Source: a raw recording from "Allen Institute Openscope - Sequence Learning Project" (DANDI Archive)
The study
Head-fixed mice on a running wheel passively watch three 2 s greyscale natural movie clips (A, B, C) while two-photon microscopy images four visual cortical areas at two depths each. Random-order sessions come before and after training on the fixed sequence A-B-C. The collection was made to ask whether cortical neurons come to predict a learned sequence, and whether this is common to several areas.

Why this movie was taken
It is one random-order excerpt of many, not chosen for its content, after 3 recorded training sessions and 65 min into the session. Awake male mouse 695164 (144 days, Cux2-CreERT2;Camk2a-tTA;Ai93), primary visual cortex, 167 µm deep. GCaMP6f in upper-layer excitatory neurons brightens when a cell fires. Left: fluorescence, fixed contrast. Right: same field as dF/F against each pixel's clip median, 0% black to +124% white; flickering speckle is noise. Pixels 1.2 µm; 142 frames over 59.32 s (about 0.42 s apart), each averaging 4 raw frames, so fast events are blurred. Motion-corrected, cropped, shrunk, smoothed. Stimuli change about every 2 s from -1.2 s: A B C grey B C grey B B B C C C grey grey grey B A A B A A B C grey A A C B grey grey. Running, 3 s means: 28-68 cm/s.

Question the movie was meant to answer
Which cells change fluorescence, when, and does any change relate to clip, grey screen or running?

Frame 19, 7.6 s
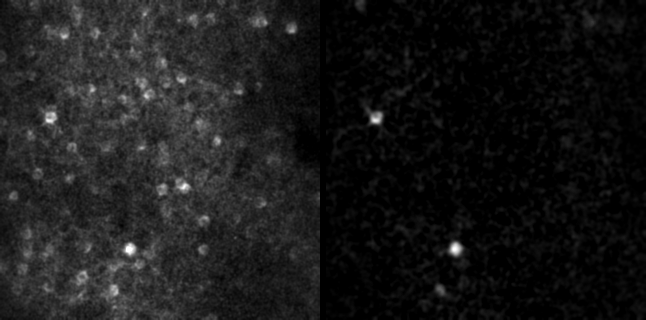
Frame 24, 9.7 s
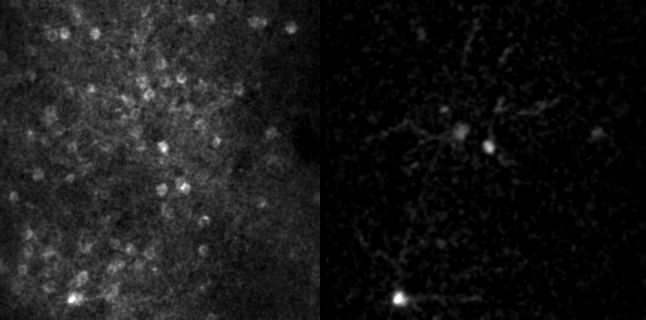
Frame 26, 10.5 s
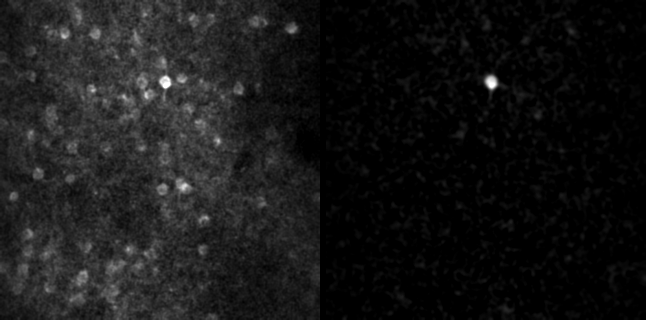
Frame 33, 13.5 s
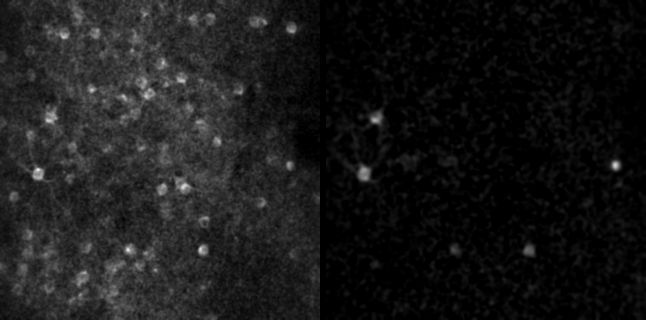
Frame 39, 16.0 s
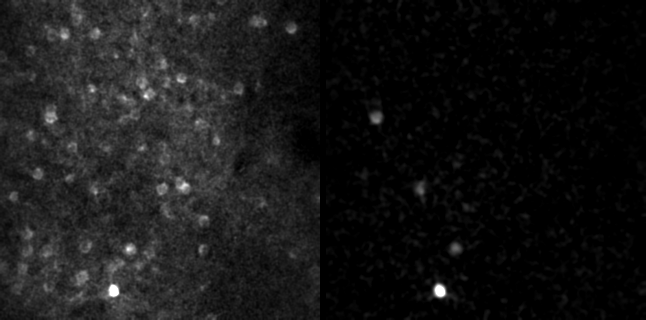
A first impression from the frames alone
One neuron becomes active late in all five grey periods, more than a second after clip offset. Frames: the top-edge neuron is clear near 6.7, 12.6, 26.1-31.6, 48.4-48.8 and 58.9-59.3 s, always after more than a second of grey. Some of the same partners join it (6.7, 26-30 and 48.8 s). Established: cells suppressed by contrast exist in mouse V1, but simple release from suppression should be faster. Inference: the delay may reflect slow disinhibition, an arousal change, or a signal of time elapsed in the usual 2 s slot. A very faint spot at its position at 25.2 s suggests the onset may sometimes be earlier and ramping.

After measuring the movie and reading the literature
A neuron that wakes late during blank screens
In one running mouse, one visual-cortex neuron was nearly silent during film clips and fired in all five blank-screen periods, with its main rise about 1.2 to 2 seconds after the clip stopped; one of its six activations came earlier, and the cause is untested.

Three tests that the claim needs could not be run: the full-rate trace over all greys of the session, eye position and pupil, and fine running speed. What follows rests on one cell and five greys.

The visual cortex contains cells that fire when images are absent. One of 46 active sources in this V1 field, at the top edge, fires late in all five grey periods. Its main rise comes 1.5, 1.8, 1.2, 1.5 and 2.0 s after grey onset, each uncertain by about 0.4 s. Late grey and the decay just after it hold 98.7% of its signal, more than the best cell reached at any circular shift. The source is soma-shaped. Against the first reader's wording, one of six activations, at 24.8-25.2 s, coincides with grey onset and fades before the main rise. It is a blip and not a ramp; the four other greys show no measurable rise before the step.

Processing could blur but hardly create this. Averaging four raw frames limits timing to 0.42 s, and a one-minute excerpt limits the count. The right panel's baseline and clipping were avoided by measuring the left panel; no soma pixel was saturated at onset, and mask choice barely matters. Frame similarity falls slightly in grey, and neuropil hardly changes.

The six-second grey shows the cell on for about five seconds, across two slot boundaries, until the next clip. This argues against a two-second timer. A late response to clip C fails, because the last grey follows B.

Partners are inconsistent, and two other grey cells start within 0.32 s in the last grey. No cell in three other grey-containing movies repeats late in every grey. One weak LM cell of the same mouse rises slowly in grey, above threshold in two of four periods, which my stricter search had missed. In the training movie, without grey, the probable same cell is silent.

My explanation, at about 55% and as inference, is slow recovery after suppression by images. The nearest paper that I opened, PMC13496207, describes stimulus-inhibited excitatory cells that rise over seconds of grey and attributes this to relaxation and not prediction. PMC12094227 reports ramps after image offset in V1. What is left as new is an abrupt step in one V1 cell after natural clips, which calcium imaging may exaggerate. Suppression itself was not seen, as the cell is already silent in clips. Running drive unmasked by blanking, and pupil or gaze changes, remain open.

The record says nothing of this, and no dataset paper was found.

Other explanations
1. Running drive unmasked when image motion stops (about 20%). For: the mouse runs at 28-68 cm/s throughout; in the other V1 movie three grey-preferring cells fire at 13.5-14.4 s and two at 15.1 s, around a running onset. Weak, because that grey also began at 12.8 s. Against: coarse 3 s running means do not track the cell (rho -0.31, p 0.18). Fine running data are missing, so it is not excluded; it can coexist.
2. Pupil, gaze or arousal change after blanking (about 15%). For: in the first grey several grey cells first cross threshold in the same frame, 6.31 s. Against: partners differ between greys. No eye data.
3. Elapsed-time or expected-slot signal at about 2 s (about 6%). For: delays of 1.2-2.0 s. Against: no pulse or reset at slot boundaries in the 6 s grey; order was random. PMC13496207 argues that such dynamics are not predictive.
4. Late response to clip C (about 2%): 4 of 5 greys follow C. Against: the last follows B, and C followed by another clip gives nothing.
5. Artefact or chance (about 2%): soma-shaped, 9-39 SD peaks, corrected for cell choice.

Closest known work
Nearest: PMC13496207 (passages opened). Layer 2/3 excitatory, VIP and SST cells in medial visual (PM) and parietal cortex; stimulus-inhibited cells ramp up over seconds of grey, also in naive mice, attributed to intrinsic relaxation and not prediction. Same: passive head-fixed mice, excitatory cells, multi-second grey rise cut by the next stimulus. Differs: 0.2 s audiovisual stimuli, stationary platform, other area, cluster averages. Left as new: one V1 cell with an abrupt step after 1.2-2 s following natural clips in a running mouse.
PMC12094227 (passages opened): visual areas including V1 ramp after image offset and through omissions; STIM-OFF clusters; 250 ms images, spikes, task.
PMC10849505 (passages opened): V1 layer 2/3 cells active about 300 ms into grey, others ramping to the end of 800 ms grey, already at baseline; shorter scale.
PMC8655498 (passages opened): V1 responses when visual flow stops, larger when running; bears on rival 1.
PMC5030095 (abstract only) and PMC7043888 (abstract only): running effects depend on visual context; VIP dynamics change with experience.

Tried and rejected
Slot timing: no 2 s pulses in the 6 s grey. Preceding clip C: fails for the grey after B. Ramping onset from the 25.2 s spot: it is the tail of a discrete blip. Average pre-step ramp: none measurable. One delay for all grey cells: two start at 0.32 s. Coarse running: not significant. Neuropil, duplicate frames, onset saturation, mask choice: do not explain it. Corrected from my first draft: 'no grey-preferring LM cell' was due to strict detection; one weak LM cell exists, and another LM hit was a clip C response. Training comparison is weak: mouse still, no grey, depth 12 µm different. Not run, no data: full-rate latency, whole-session greys, isolated against long greys in number, pupil and gaze.

